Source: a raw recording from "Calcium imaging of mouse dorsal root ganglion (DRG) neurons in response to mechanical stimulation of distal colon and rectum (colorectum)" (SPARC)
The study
The authors remove mouse colorectum with its spinal nerves and T12 to S1 DRGs, keep them in warm Krebs solution, and image GCaMP6f in VGLUT2 sensory neurons (brighter when calcium rises) during distension, mucosal shear and chemical stimuli, to map responding neurons.

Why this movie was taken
It is one of many routine recordings, not chosen for its content. It shows the L2 ganglion of a female, 19.7 weeks, zymosan group (not explained in the record). The file name suggests graded colorectal distension, probably 15 to 60 mmHg; onset times are not recorded. Only a small share of a ganglion's neurons serve the colon. Top: widefield fluorescence, reduced in size. Bottom: same field, aligned, each spot's rise over baseline relative to its surroundings (black none, white 4%), lightly smoothed. This hides field-wide changes; focus shifts, movement or debris can light it up, and rings or crescents are probably dust. 175 frames over about 35 s (timed from this mouse's other recordings), one in 12 kept, so brief events can be missed. Scale unknown.

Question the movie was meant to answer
Do any neurons in this ganglion change their calcium signal during the probable distension, and if so, where and when?

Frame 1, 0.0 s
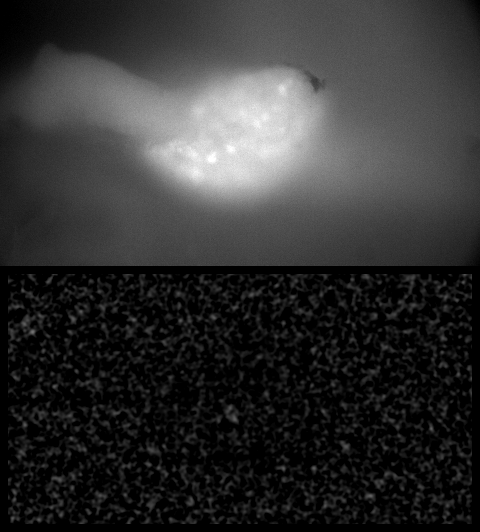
The L2 dorsal root ganglion holds the cell bodies of sensory neurons whose axons split, one branch running out to peripheral tissue and the other into the spinal cord. The ganglion is the bright oval swelling, and the paler cord tapering away from it is probably a spinal nerve or root carrying those axons. In the colon wall, stretch is known to open mechanically gated channels in afferent endings. If the endings reach threshold, spikes travel to the ganglion and can invade the soma, where voltage-gated calcium channels admit the calcium that GCaMP6f reports. The probable pressure steps therefore test which VGLUT2 somata receive colonic input and at what stretch they are recruited. Only a few should respond, since most L2 neurons serve other targets such as skin and muscle, and tracing places the main thoracolumbar input of the mouse colorectum at T13 to L1 (cited in PMC6513768).

At this moment the ganglion appears to be at rest. A handful of somata stand out, clustered near the cord-side edge and scattered across the body, but standing brightness may reflect more GCaMP6f, higher resting calcium or a position nearer the focal plane, not firing. The rise-over-baseline map shows mostly noise grain inside and outside the ganglion. One faint patch lies against the edge of a bright mid-ganglion soma, too weak to call activity from one frame.

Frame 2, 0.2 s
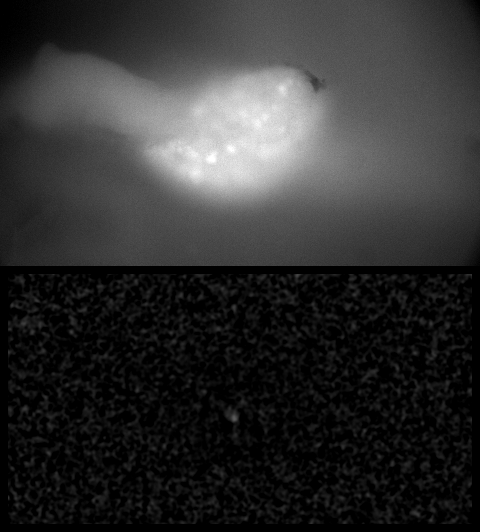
One soma in the middle of the ganglion, or a dimmer cell pressed against it, may hold slightly more calcium than its baseline, while the rest of the ganglion stays quiet. The faint patch from the first frame persists and is clearer against weaker surrounding grain, so random noise is a less likely explanation. The rise is small, about 1% on the map, and the raw view shows no obvious brightening of the cell.

The position argues for caution: the patch hugs one edge of the bright soma, whereas calcium filling that soma should brighten its centre most. A small dark speck, probably debris, also lies just beside it. If the signal is real, a few spikes invading a dim neighbouring soma could have opened voltage-gated calcium channels, from spontaneous firing or an early colonic input. A tiny displacement of a bright cell against a dimmer surround could also produce a one-sided patch. No other soma stands out, so there is no sign of group recruitment.

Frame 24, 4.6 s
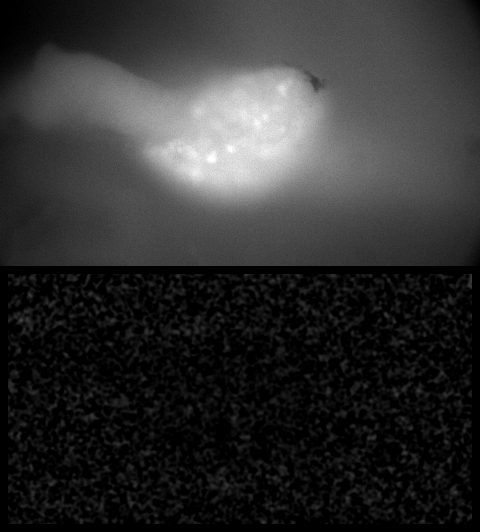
The ganglion shows no clear spike-driven response so far, and the early signal at the mid-ganglion soma is probably not calcium being cleared from that cell. The patch fades slowly, reaching roughly half its strength by 3 to 4 s, and at 4.6 s it is close to the grain but not fully lost. It stays along one edge of the soma throughout. After single spikes GCaMP6f in DRG somata of this type of preparation usually returns to baseline within 1 to 2 s (PMC6513768), so a brief burst before the recording should have faded faster. Slow creep of the bright soma by a fraction of its width, settling of focus, or the debris speck beside it fits a one-sided, slowly shrinking crescent better. A dim neighbour slowing its firing remains possible.

A second, very weak rise appears near the ganglion's upper margin from about 3 to 4.4 s. It is soma-sized and stands a little above the grain, so a few spikes could have loaded a dim cell there, but it is too faint to count as recruitment.

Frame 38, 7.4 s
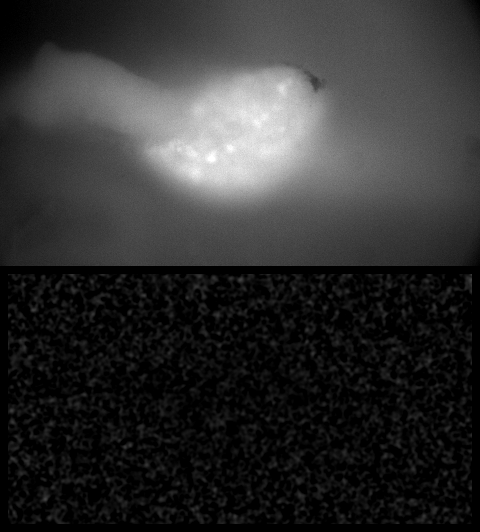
The ganglion is nearly quiet from 4.6 to 7.4 s, with two signals near the limit of detection. The patch at the edge of the mid-ganglion soma is still faintly there at 5.0 to 5.4 s and sinks into the grain by about 7 s, completing a slow fade rather than starting a new response. The other standing-bright somata hold their level, which fits high GCaMP6f content or a position near the focal plane better than changing activity.

The spot near the upper margin rises weakly again at about 6 to 6.5 s, at the same place as before 4.6 s and for about a second. Recurrence in one soma-sized place is harder to explain as noise, so a dim neuron may be firing a few spikes there. The tissue image shifts very slightly at the same moment, so movement is not excluded.

Either the distension has not begun, or the pressure is too low to recruit afferents strongly. Brief events between samples and responses in deeper, blurred neurons could still be missed.

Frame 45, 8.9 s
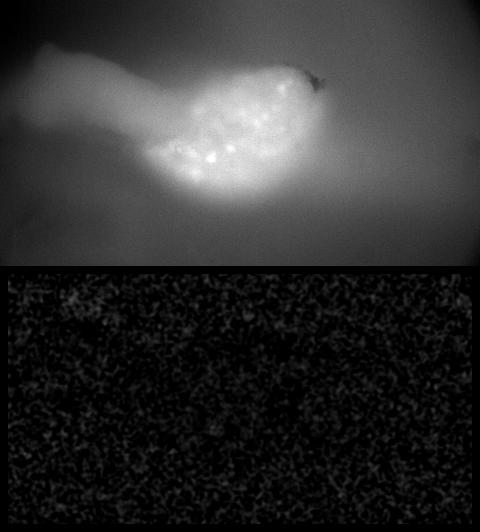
The L2 ganglion still shows no convincing neuronal response: through 8.6 s no soma rises clearly above the grain. At 8.9 s a faint, diffuse patch appears beside the cord's upper margin, largely in the dim surround just outside the nerve and far from the bright somata. In the same frame the part of the ganglion farthest from the cord dims broadly by about half a percent. A brightening outside the nerve cannot be calcium entering axons, and a simultaneous broad dimming over somata suggests a passing shadow or a brief disturbance of the light path, perhaps with a little tissue movement. If the colon began to distend here, it could be pulling on the attached nerve, but with no pressure record that is only a guess.

A much fainter patch also appears at or just below the brightest soma of the ganglion. A few spikes could have reached this cell and admitted a little calcium, but uneven dimming around a bright cell, or a small shift of it, would give the same signal. Seen in one frame and barely above the grain, it does not count as recruitment; a real somatic transient should persist for several frames.

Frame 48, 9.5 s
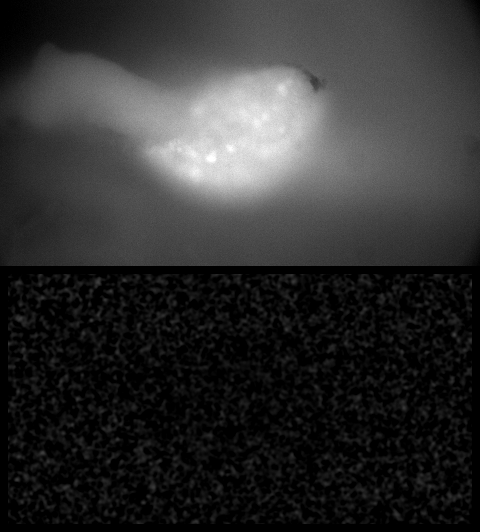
The ganglion makes no calcium response here, and the faint signals from 8.9 s look optical or mechanical rather than neuronal. The patch beside the cord's upper margin weakens by 9.1 s and is gone by 9.3 s. Meanwhile the broad dimming, over the far side of the ganglion at 8.9 s, now covers the junction of cord and ganglion, where about 1% of the light is lost at 9.1 to 9.3 s before full recovery by 9.5 s. Neurons spread over such an area would not lose calcium together and regain it within half a second. A dip that appears in one place and then another, without a matching gain beside it, fits something out of focus passing over the tissue, or a ripple in the bath, better than the cord shifting and settling back. A small movement may have accompanied it, but tissue edges show no clear displacement.

The weak patch at the brightest soma was already lost by 9.1 s. A single spike usually leaves GCaMP6f raised for 1 to 2 s in such somata (PMC6513768), so spike-driven entry is unlikely there. No colonic afferent has visibly been recruited.

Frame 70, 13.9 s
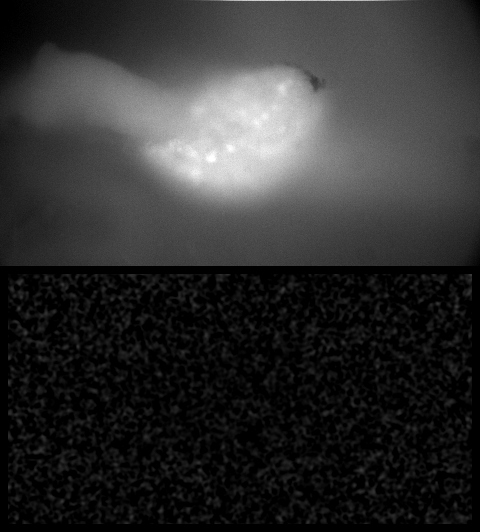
The ganglion stays quiet: from 9.5 to 13.9 s no soma builds a calcium rise that lasts from one sampled frame to the next, and the map over the ganglion holds only grain. The brightest mid-ganglion soma keeps its standing brightness without a new patch, which supports reading its faint signal at 8.9 s as an artefact rather than spike-driven calcium entry. A faint patch follows the cord's lower margin at about 11.9 s and is gone within half a second. It hugs a tissue edge, so a slight movement of the cord explains it better than axonal calcium. A small spot at 12.9 to 13.5 s lies well outside the ganglion, so it is debris and not a neuron responding.

If the disturbance at 8.9 s marked the start of distension, which is only a guess, about five seconds have passed without visible recruitment. Colonic afferents in view could then be below threshold, or absent from the focal plane. It is equally possible that no pressure has yet been applied.

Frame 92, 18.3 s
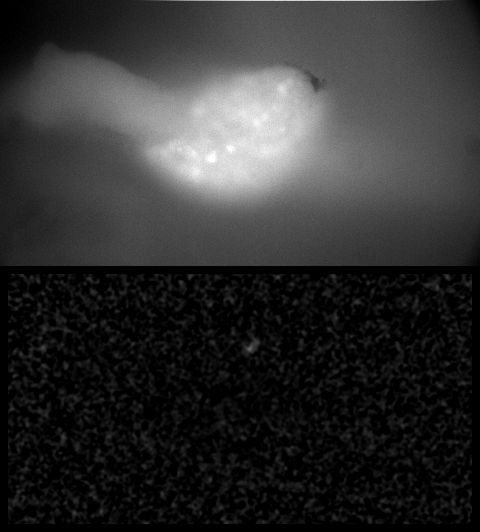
A neuron in the upper part of the ganglion, near its margin, may have just begun to respond, after more than four seconds of quiet. No soma rises clearly above the grain until a weak patch at 18.1 s; by 18.3 s this is compact, about the size of a soma or slightly larger, and stands at about 1%. The rise takes under half a second. That fits spikes invading a soma and opening voltage-gated calcium channels, with GCaMP6f following quickly. The place is the one where very weak rises were seen at about 3 to 4.4 s and 6 to 6.5 s, which makes a real, dim neuron more likely.

The patch lies away from the brightest somata, which stay flat. This makes movement less likely than at 8.9 s, though a local focus change remains possible. No distinct bright cell is visible there in the raw view, so the neuron could be dim at rest or slightly below focus.

Only two sampled frames cannot establish recruitment: a true transient should grow or persist. Distension could be the trigger, but spontaneous firing would look the same.

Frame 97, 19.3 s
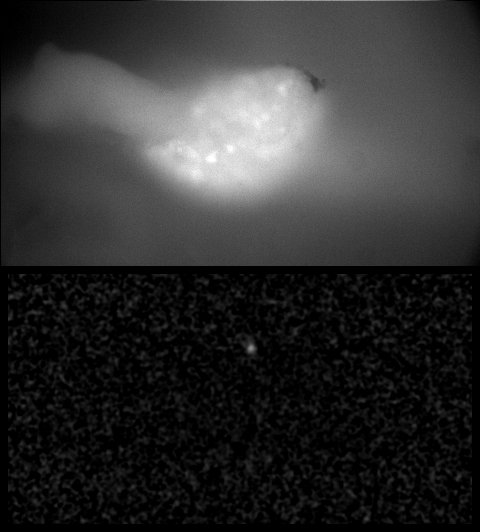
One neuron near the upper margin of the ganglion is now very probably responding: its calcium signal holds through every sampled frame from 18.3 to 19.3 s and grows to about 2% on the map, reaching its top near 19.1 s. The patch also tightens into a compact, soma-sized core with a faint fringe, which could be scattered light or a second, weaker source. This persistence supports the tentative reading at 18.3 s.

GCaMP6f follows a single spike within a few hundred milliseconds at most, so a climb lasting about a second suggests that spikes keep arriving and each adds calcium faster than the soma clears it. Such summation is known in DRG somata, where it begins above about one spike every two seconds (PMC6513768). A train like this would fit an afferent under sustained stretch, but spontaneous firing could do the same. Bright, widefield haze from other cells dilutes the change, so the true rise in this soma is probably larger.

The bright somata stay flat, so tissue movement is now a poor explanation, though a slow local focus drift is not excluded. No other neuron has joined, so recruitment, if this is distension, is limited to one visible cell.

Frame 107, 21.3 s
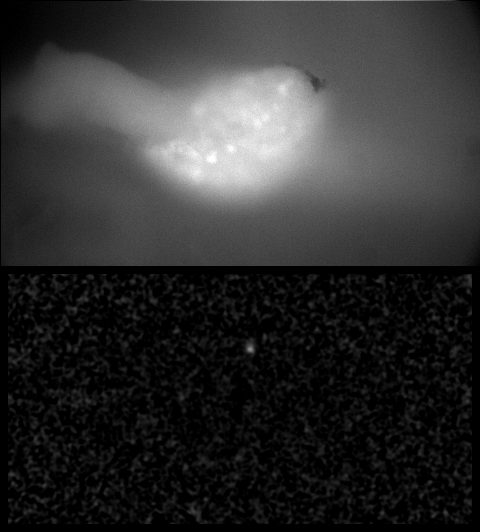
The neuron near the ganglion's upper margin does not hold a flat plateau: its calcium sags and then climbs again while never returning to baseline. From its top near 19.1 s the signal falls by roughly a quarter to a third by 20.3 to 20.5 s, then rises almost to its first height by about 21.1 s. The swing is larger than the flicker seen elsewhere in the ganglion. In comparable preparations GCaMP6f in DRG somata recovers within 1 to 2 s of a spike (PMC6513768), so a signal still high after two seconds needs continuing spikes. The dip probably marks sparser firing, and the second climb a fresh volley.

An afferent under held pressure could fire in such bursts, for example if muscle contractions added to the stretch, but no pressure or colon motion is recorded. A spontaneously bursting cell would look the same.

At 21.3 s a faint band follows the cord's lower margin, probably a small movement rather than axonal calcium. The neuron's second climb began before it. No second soma has joined, so visible recruitment remains one cell.

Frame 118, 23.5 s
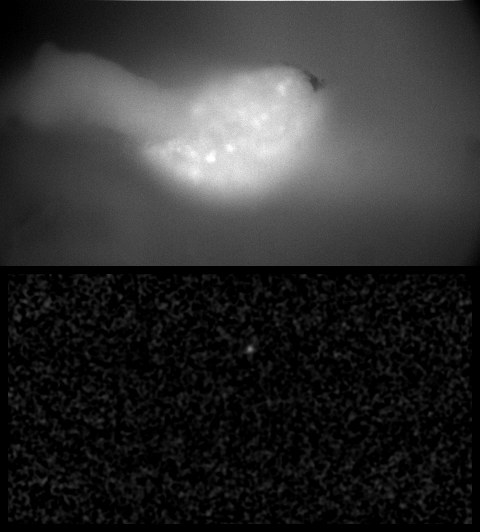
The neuron near the ganglion's upper margin sends its calcium through another cycle: after the climb at 21.1 s the signal sags to about 1.1% by 22.5 to 22.9 s, then climbs a third time to a top at about 23.3 s, slightly lower than the two before it. The three tops, near 19.1, 21.1 and 23.3 s, are therefore about two seconds apart, and the signal stays well above baseline between them.

This pattern suggests repeated volleys of spikes riding on firing that continues at a lower rate. Each top is a little smaller than the last, as would happen if a stretch afferent adapted to held pressure and each volley carried fewer spikes. A slow spontaneous rhythm, or contractions of the colon wall pulling on its endings, could time the volleys equally well. Passive clearance after one early burst is now a poor explanation, because it cannot produce new climbs.

The faint band along the cord's lower margin is gone by about 22 s while the neuron's signal persists, which supports reading the band as brief movement. No second soma joins.

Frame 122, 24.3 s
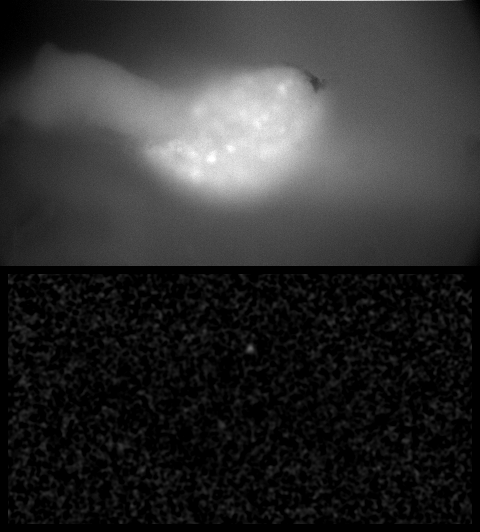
The neuron near the ganglion's upper margin still holds its calcium raised, now about six seconds after its signal appeared, but it is coming down from its third top. The patch stays in place in every sampled frame from 23.5 to 24.3 s while its signal eases by about a tenth, to roughly 1.1% averaged over the soma. This is the same kind of sag that followed the first two tops, so volleys may again be giving way to sparser firing. Under a second is too short to tell whether another climb will come.

At 24.3 s a very faint patch appears beside the brightest mid-ganglion soma. Similar weak patches lie outside the ganglion, and the soma itself does not brighten, so grain or slight movement of a bright cell explains it better than spikes. Visible recruitment, if this is distension, remains one neuron.

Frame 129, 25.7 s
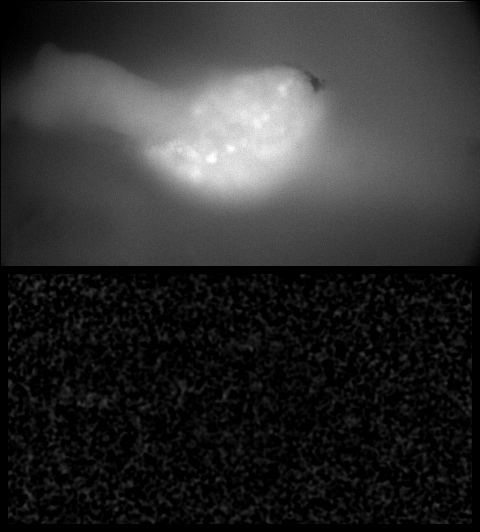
The neuron near the ganglion's upper margin is losing its calcium signal, probably because its spikes have stopped or become sparse. Its patch is still compact at 24.5 s, weakens by 24.7 to 24.9 s, and by 25.7 s is only a broad trace barely above the grain. The next climb, due near 25.4 s if the two-second rhythm had continued, does not come. A loss within one to two seconds matches the usual recovery of GCaMP6f in DRG somata after spikes end (PMC6513768), as calcium pumps and internal stores clear the soma. It also supports the view that continuing spikes kept the signal up until now. Release of pressure, adaptation of a stretch afferent or the end of a spontaneous train could each have ended the firing.

A faint band along the cord's lower margin by 25.5 s hints at slight tissue movement. The fade began before the band, and the sharpness of the bright somata changes by less than about 1%, so defocus can have contributed little. No other soma responds.

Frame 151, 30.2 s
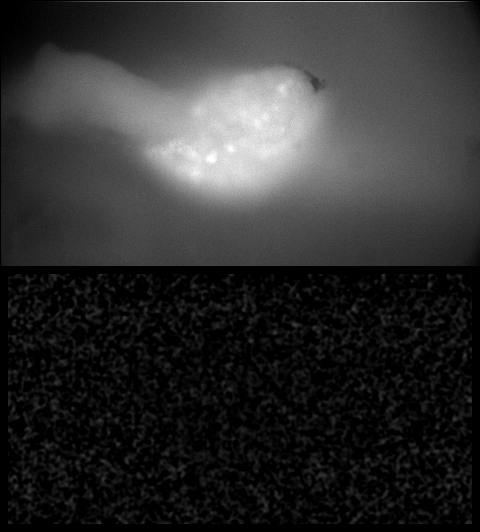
The neuron near the ganglion's upper margin has returned to baseline and stays there: the trace left at 25.7 s is gone by about 26.6 s, and no patch reappears there through 30.2 s. The neuron's firing probably stopped or became too sparse to load the soma, letting membrane pumps and internal stores clear the remaining calcium.

The main response therefore lasted about seven and a half seconds, with three tops about two seconds apart and no later rebound. A stretch afferent released from pressure, or fully adapted to it, could behave this way, but so could one spontaneous bout of bursting. Without pressure timing, its end cannot be tied to the stimulus.

The cord's lower margin brightens faintly again at about 26.6 to 27 s, probably another slight movement, and the upper neuron does not follow it. That is further evidence that such movement does not by itself light up this spot. No other soma rises above the grain. If a further pressure step fell in this interval, it recruited no visible neuron, though brief or deep responses could be missed.

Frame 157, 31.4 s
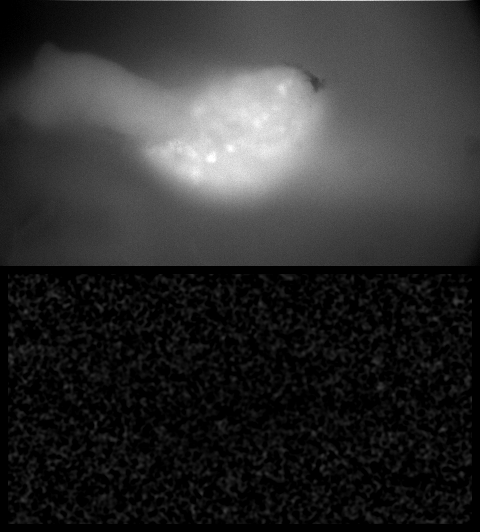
The ganglion stays quiet: from 30.2 to 31.4 s no soma raises its calcium above the grain. The neuron near the upper margin remains at baseline, now nearly five seconds after its trace was lost at about 26.6 s. Any spikes still reaching its soma must be too few to build up a visible calcium load. The bright somata stay crisp and the cord margins flat, so neither movement nor defocus is likely to be hiding a response.

This quiet adds little about the cause of the earlier episode. A stretch afferent after pressure release, one fully adapted to held pressure, or a cell between spontaneous bouts could all look like this. The two-second rhythm seen within the episode has not resumed, so it was not a continuous pacemaker-like discharge, but the gap is still too brief to rule out bouts that repeat at longer intervals. Visible activation remains that single, probable neuron.

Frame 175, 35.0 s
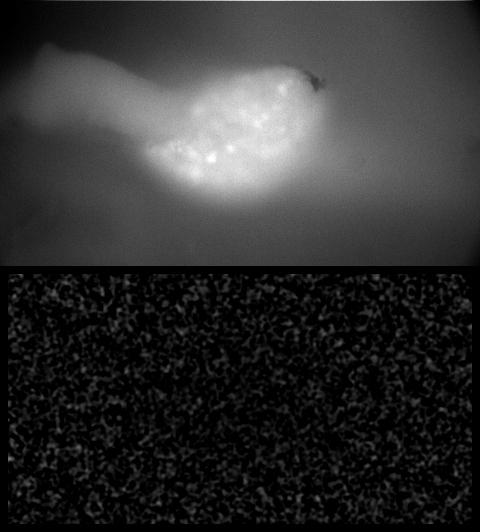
The ganglion ends the recording quiet: from 31.4 to 35.0 s no soma raises its calcium above the grain. The grain is coarser at 35.0 s, but equally so outside the ganglion, so it is noise rather than many neurons activating weakly. The neuron near the upper margin stays at baseline for more than eight seconds after its trace was lost, so its firing has probably stopped or become too sparse to load the soma.

Across the movie, one neuron very probably responded, from about 18.1 to 25.7 s, with a rise over about a second, three tops about two seconds apart on a raised floor, and a reversible fall. Much weaker rises at the same place near 3.6 and 6.2 s may have been the same cell firing a few spikes. The early patch beside the mid-ganglion soma was probably not calcium in that soma. One responder fits the small colonic share of L2 neurons, and stretch with repeated volleys could explain the episode. However, without pressure timing distension cannot be separated from spontaneous firing, and graded recruitment across pressure steps is not seen. Repeating the same steps with logged pressure would test whether this cell is a colonic afferent.

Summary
The L2 ganglion houses sensory neuron somata whose peripheral axons reach the colon, skin, muscle and other targets. Colonic stretch is known to trigger spikes in afferent endings; spikes invading a soma open calcium channels, and GCaMP6f brightens. Pumps and internal stores then clear the calcium, usually within 1 to 2 s of the last spike in this type of preparation (PMC6513768).

At the start, a faint patch hugged one edge of a bright mid-ganglion soma and faded over about 7 to 8 s. Its position and slowness point to cell creep, focus settling or nearby debris more than to calcium in that soma. A spot near the upper margin rose very weakly at about 3 to 4.4 s and 6 to 6.5 s. A broad shadow crossed the tissue at 8.9 to 9.3 s. From 18.1 s the neuron at the upper-margin spot rose clearly, to about 2% at 19.1 s. Its calcium then sagged and climbed again, with tops near 21.1 and 23.3 s, never reaching baseline between them. It weakened from 24.7 s, left only a trace at 25.7 s and was at baseline by 26.6 s. No other soma convincingly joined, and the ganglion remained quiet to 35.0 s.

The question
Partly answered. One neuron, near the ganglion's upper margin, very probably changed its calcium signal, from about 18.1 to 25.7 s. It is absent at 8.9 s, compact and clear at 19.3 s, still present at 24.3 s and gone at 35.0 s. Its fixed position, persistence, repeated climbs and full return argue against noise or passing movement, although focus drift is not fully excluded. It was the only clear responder in the ganglion.

The movie does not show that distension caused this, because pressure timing is missing. In an earlier study with similar equipment, steps of 15, 30, 45 and 60 mmHg lasted 5 s each, and low-threshold afferents answered every step (PMC6513768). One episode of about 7.5 s does not show that pattern, but the protocol here may differ. In other recordings of this ganglion, a spot within about a soma's width of this place lit up during one of two mucosal flow runs, at another focal depth, but not during the other distension run. If it is the same cell, its activity is not tied to distension alone. Spontaneous firing remains possible, and brief or deep responses could have been missed.

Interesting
1. The responder's calcium peaked three times, about two seconds apart, on a raised floor, then was lost within one to two seconds. This suggests repeated volleys during continuing firing, rather than one burst clearing slowly. Fairly sure of the peaks, unsure of their cause: adaptation with bursts, colon contractions and a spontaneous rhythm all fit. Analysing every frame, and recording spikes from this soma together with pressure and colon motion, would test it.

2. The responder was not distinct at rest, while the standing-bright somata showed no convincing evoked rise. Resting brightness may therefore reflect GCaMP6f content, focus or cell health more than readiness to fire. Low confidence from one cell. High-potassium depolarization at the end, with optical sectioning, would show which bright and dim somata can respond.

3. The same spot may have risen weakly near 3.6 and 6.2 s, at a quarter to a third of the main height. If real, the neuron was firing sparsely long before its main episode, which would favour ongoing activity or graded recruitment over a single late threshold. Low confidence, because these rises barely clear the grain. A longer baseline before logged pressure steps would separate the two.

